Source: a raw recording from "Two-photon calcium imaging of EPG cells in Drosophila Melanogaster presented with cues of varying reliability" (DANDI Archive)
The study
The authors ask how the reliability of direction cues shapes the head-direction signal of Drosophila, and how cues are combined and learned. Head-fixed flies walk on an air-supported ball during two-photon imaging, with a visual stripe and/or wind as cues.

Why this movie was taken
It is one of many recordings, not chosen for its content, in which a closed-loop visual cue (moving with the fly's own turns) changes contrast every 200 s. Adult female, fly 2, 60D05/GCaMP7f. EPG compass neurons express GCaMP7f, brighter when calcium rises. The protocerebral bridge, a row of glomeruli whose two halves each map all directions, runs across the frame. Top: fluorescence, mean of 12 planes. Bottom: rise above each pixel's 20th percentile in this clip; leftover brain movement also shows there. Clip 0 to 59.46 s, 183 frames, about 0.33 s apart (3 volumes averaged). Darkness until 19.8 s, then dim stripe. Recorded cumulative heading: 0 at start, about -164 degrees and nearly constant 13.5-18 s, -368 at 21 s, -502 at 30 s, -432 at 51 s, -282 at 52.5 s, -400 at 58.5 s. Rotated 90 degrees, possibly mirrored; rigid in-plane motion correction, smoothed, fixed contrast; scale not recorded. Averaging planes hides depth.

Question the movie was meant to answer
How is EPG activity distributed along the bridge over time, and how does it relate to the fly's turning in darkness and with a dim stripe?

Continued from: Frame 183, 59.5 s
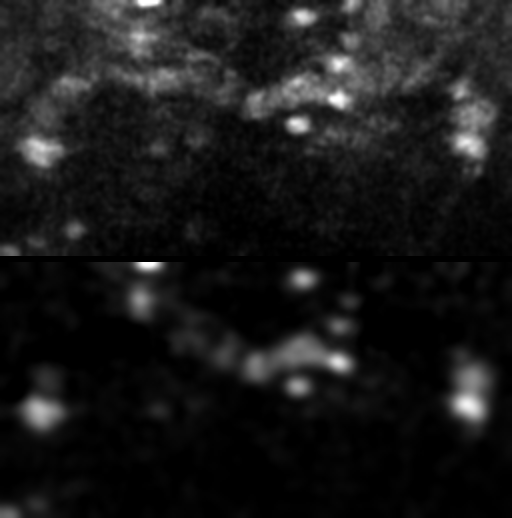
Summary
EPG neurons in the ellipsoid body hold a heading estimate as one calcium bump and relay it to both halves of the bridge. From other work, recurrent excitation and inhibition sustain the bump, PEN neurons shift it as the fly turns, and ring neurons anchor it to visual cues.

In darkness, paired peaks swung out and back (0-7.5 s), then advanced in steps by about three glomeruli (7.5-13.4 s). They dimmed but held their place while heading was nearly constant (14.0-18.3 s). As turning resumed, the bump surged onward and crossed the map's wrap point (18.9-20.6 s), completing roughly one lap.

Under the dim stripe, which appeared at 19.8 s, the bump retreated by more than a glomerulus without a matching recorded turn (22.5-24.5 s). It came forward again, flattened at 28.1 s and re-formed further forward at 29.4 s during a large negative turn. It then swung back and forth until 45.7 s. After weakening again at 51.3 s, it raced backward by 52.6 s, went forward across the wrap point by 58.5 s, and was starting back at 59.5 s.

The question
The movie answers the question partly. EPG activity forms matched peaks of about two to four glomeruli per half, with three lit patches near the wrap point (0, 20.6, 59.5 s) and two further away (29.4 s). In darkness, the bump holds when the fly stops turning and stays within about 40 degrees of the recorded heading (0-19.5 s), so self-motion can drive it. Under the dim stripe it still usually moves in the direction of turning, and some shifts match well (28.7-30, 45.1-45.7, 55.5-58.5 s). Tracking is looser, however: the bump departs from heading by 50 degrees or more at several times and by about 90 at 57 s. The stripe's appearance causes no immediate jump. Heading is sampled every 1.5 s, so brief turns can be missed, and the stripe turns with the fly, so its contribution cannot be separated. One transition cannot establish a contrast effect. In another fly crossing from darkness to the dim stripe, a rough measurement gave the opposite order, with the larger wandering in darkness.

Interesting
1. The bump repeatedly retreats further than the recorded turn (22.5-24.5, 33.0-33.7, 54.6-56.2 s). A weak visual pull, self-motion error or brief unsampled turns could explain this. I am fairly confident of the mismatch, not of its cause. Full-rate heading and displacing the stripe independently of the fly would test it.

2. Bump strength and position can separate. Activity weakened at 16.3, 28.1 and 51.3 s. It held its heading at the standstill; around 28.1 and 51.3 s it matched heading poorly, then returned close to it in the next large turn. The network may store direction at low activity. I am fairly confident for the standstill, less so for the others, where brain movement adds to a fading already under way. A calcium-insensitive fluorophore alongside would test this.

3. The two readouts are unequal near the wrap point: outer-end glomeruli outshine their medial partners in swings either way (18.9, 52.6 s). Expression, axon anatomy or imaging depth probably explains this; real output asymmetry is possible. Per-glomerulus normalisation, plane-by-plane analysis and repeats in other flies would help.

4. Three probable EPG cell bodies seem tuned to bump position, consistently in both halves of the clip: two to directions slightly forward of the starting position, and one near that position. Confidence is moderate for the tuning and low for identity. Single-cell labelling would test it.

